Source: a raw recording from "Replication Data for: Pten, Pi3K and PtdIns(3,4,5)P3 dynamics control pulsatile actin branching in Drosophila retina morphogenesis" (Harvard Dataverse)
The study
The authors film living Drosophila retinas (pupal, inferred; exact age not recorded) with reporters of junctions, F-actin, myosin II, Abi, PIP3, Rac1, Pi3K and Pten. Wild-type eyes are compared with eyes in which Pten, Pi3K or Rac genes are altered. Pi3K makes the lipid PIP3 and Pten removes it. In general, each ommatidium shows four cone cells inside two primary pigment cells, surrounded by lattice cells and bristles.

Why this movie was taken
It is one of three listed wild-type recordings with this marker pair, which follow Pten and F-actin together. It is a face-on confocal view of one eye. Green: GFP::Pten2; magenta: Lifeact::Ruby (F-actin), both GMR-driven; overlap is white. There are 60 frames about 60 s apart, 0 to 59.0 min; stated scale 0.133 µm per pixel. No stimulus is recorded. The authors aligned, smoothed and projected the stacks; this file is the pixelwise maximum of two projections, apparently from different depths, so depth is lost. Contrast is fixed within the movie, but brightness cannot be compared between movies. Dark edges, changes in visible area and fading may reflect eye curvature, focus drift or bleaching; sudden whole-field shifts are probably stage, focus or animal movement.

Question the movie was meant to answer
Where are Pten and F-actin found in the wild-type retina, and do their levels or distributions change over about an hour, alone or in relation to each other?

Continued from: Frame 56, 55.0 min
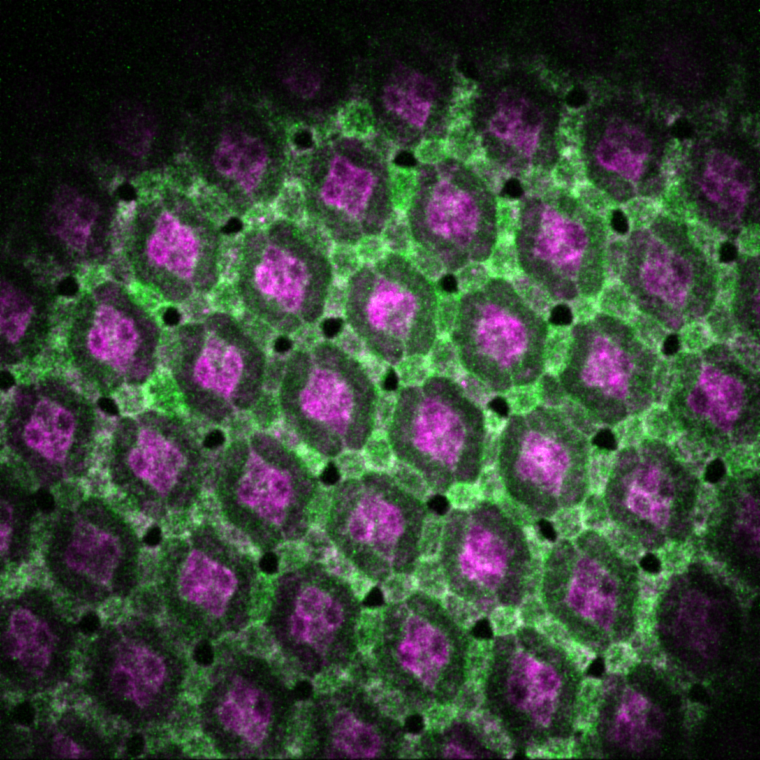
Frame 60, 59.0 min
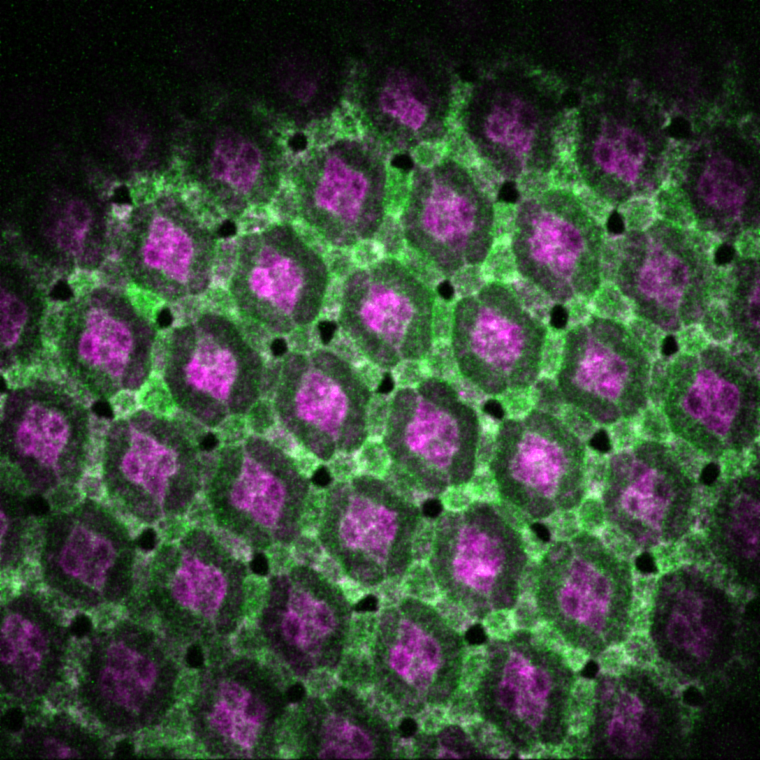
The lattice ends the hour with a bristle-side cell still contracted at the upper-left margin. Its patch, rich in both reporters, remains compact at 58–59 min, about 1.5 µm long, and has not disappeared as the three similar profiles did. The array steps about 0.5 µm at 56 min.

Below and right of the central ommatidium, a Lifeact punctum already visible at 55 min is elongated at 57 min and compact again at 58–59 min without matching GFP::Pten, another uncoupled actin assembly. The edge cell just right of the central ommatidium is an even strip again by 58–59 min, with its earlier waist gone. Left of centre, the Pten-rich edge cell is a shorter wedge and the cell below it a compact triangle; both remain high in Pten.

Over the hour GFP::Pten has risen by about a fifth in central lattice cells and more steeply in primary pigment and cone cells, while Lifeact rose by less than a tenth in lattice and cone cells. Continuing transgene expression, different bleaching or a slow change in sampling could produce this, so it is not evidence of regulation. Locally, Pten is high throughout some cells and concentrates with F-actin in small profiles that shrink beside bristles. This is co-occurrence; whether Pten controls actin here, through PIP3 and Rac, is untested.

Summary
The fly retina holds a fixed array of ommatidia while its lattice is still refined. Cone-cell cores stay rich in F-actin, and GFP::Pten is strongest in lattice cells.

The main event is the stepwise loss of small lattice cells wedged against bristles. Three profiles rich in both reporters, about 2–3 µm long, shrink one way to intense spots and vanish: above centre (compact at 14, almost gone by 23–24 min), left of and below centre (compact at 23–24, gone by 36–37 min) and left of centre (compact at 39–43, gone by about 50 min). Each time the neighbouring lattice cell extends to the bristle. A fourth, at the upper-left margin, is still compact at 59 min. These are probably surplus cells leaving the surface: in other work about a third of lattice cells are removed by apoptosis [PMC1950886]. No death marker is present.

Other changes reverse. A joint patch at a lattice contact in the upper right lasts from 2 to 13 min, and an edge cell right of the central ommatidium narrows from about 26 min and recovers by 55–59 min. Lifeact puncta form without extra Pten, mainly from 19 min.

PIP3, Rac and myosin are not measured. Whole-array steps at 16, 29, 42, 46 and 56 min are in-plane: the three largest change no sharpness.

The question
Partly answered. F-actin is strongest in cone cells, with weaker signal along lattice-cell contacts. GFP::Pten is strongest in lattice cells, weaker in primary pigment cells, and often fills the whole apical profile. Over the hour GFP::Pten rises about 20% in central lattice cells and more in primary pigment and cone cells, while Lifeact rises less than 10% in lattice and cone cells. Expression, bleaching or sampling could explain this. The reporters concentrate together in shrinking bristle-side cells, with Pten high first and Lifeact rising late. Lifeact also rises alone in puncta, and Pten-rich cells change shape without matching Lifeact. The coupling is therefore local and inconsistent. Merged depths and one-minute sampling leave membrane localisation and causation unresolved, and GMR-driven fusion protein may not reflect endogenous Pten.

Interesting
1. Neighbouring lattice cells keep different Pten levels. The edge cell left of centre stands out from 0 to 59 min, despite dimming around 33–36 min. This could mean uneven transgene expression or regulated Pten stability. The difference is clear; its cause is not. Tagging endogenous Pten alongside a neutral GMR-driven fluorescent protein would separate these.

2. Lifeact puncta recur in one lattice cell left of and above centre from 19 min on, changing position each minute, usually without matching Pten. They could be endocytic or cortical actin assemblies. Recurrence is fairly secure; identity is a guess. Faster single-plane imaging with clathrin, Abi and myosin markers would test it.

3. In the three vanishing bristle-side cells, GFP::Pten is high while the profile shrinks and Lifeact peaks only as it closes. In the pupal notum, F-actin likewise builds up only in about the last 10 min of extrusion [PMC9233712]. Pten might mark or help such cells, or simply be crowded into less surface. The shrinkage is secure, the order moderately so, the cause unknown. A caspase sensor, a junction marker and a PIP3 reporter, with Pten mutant eyes, would test it.

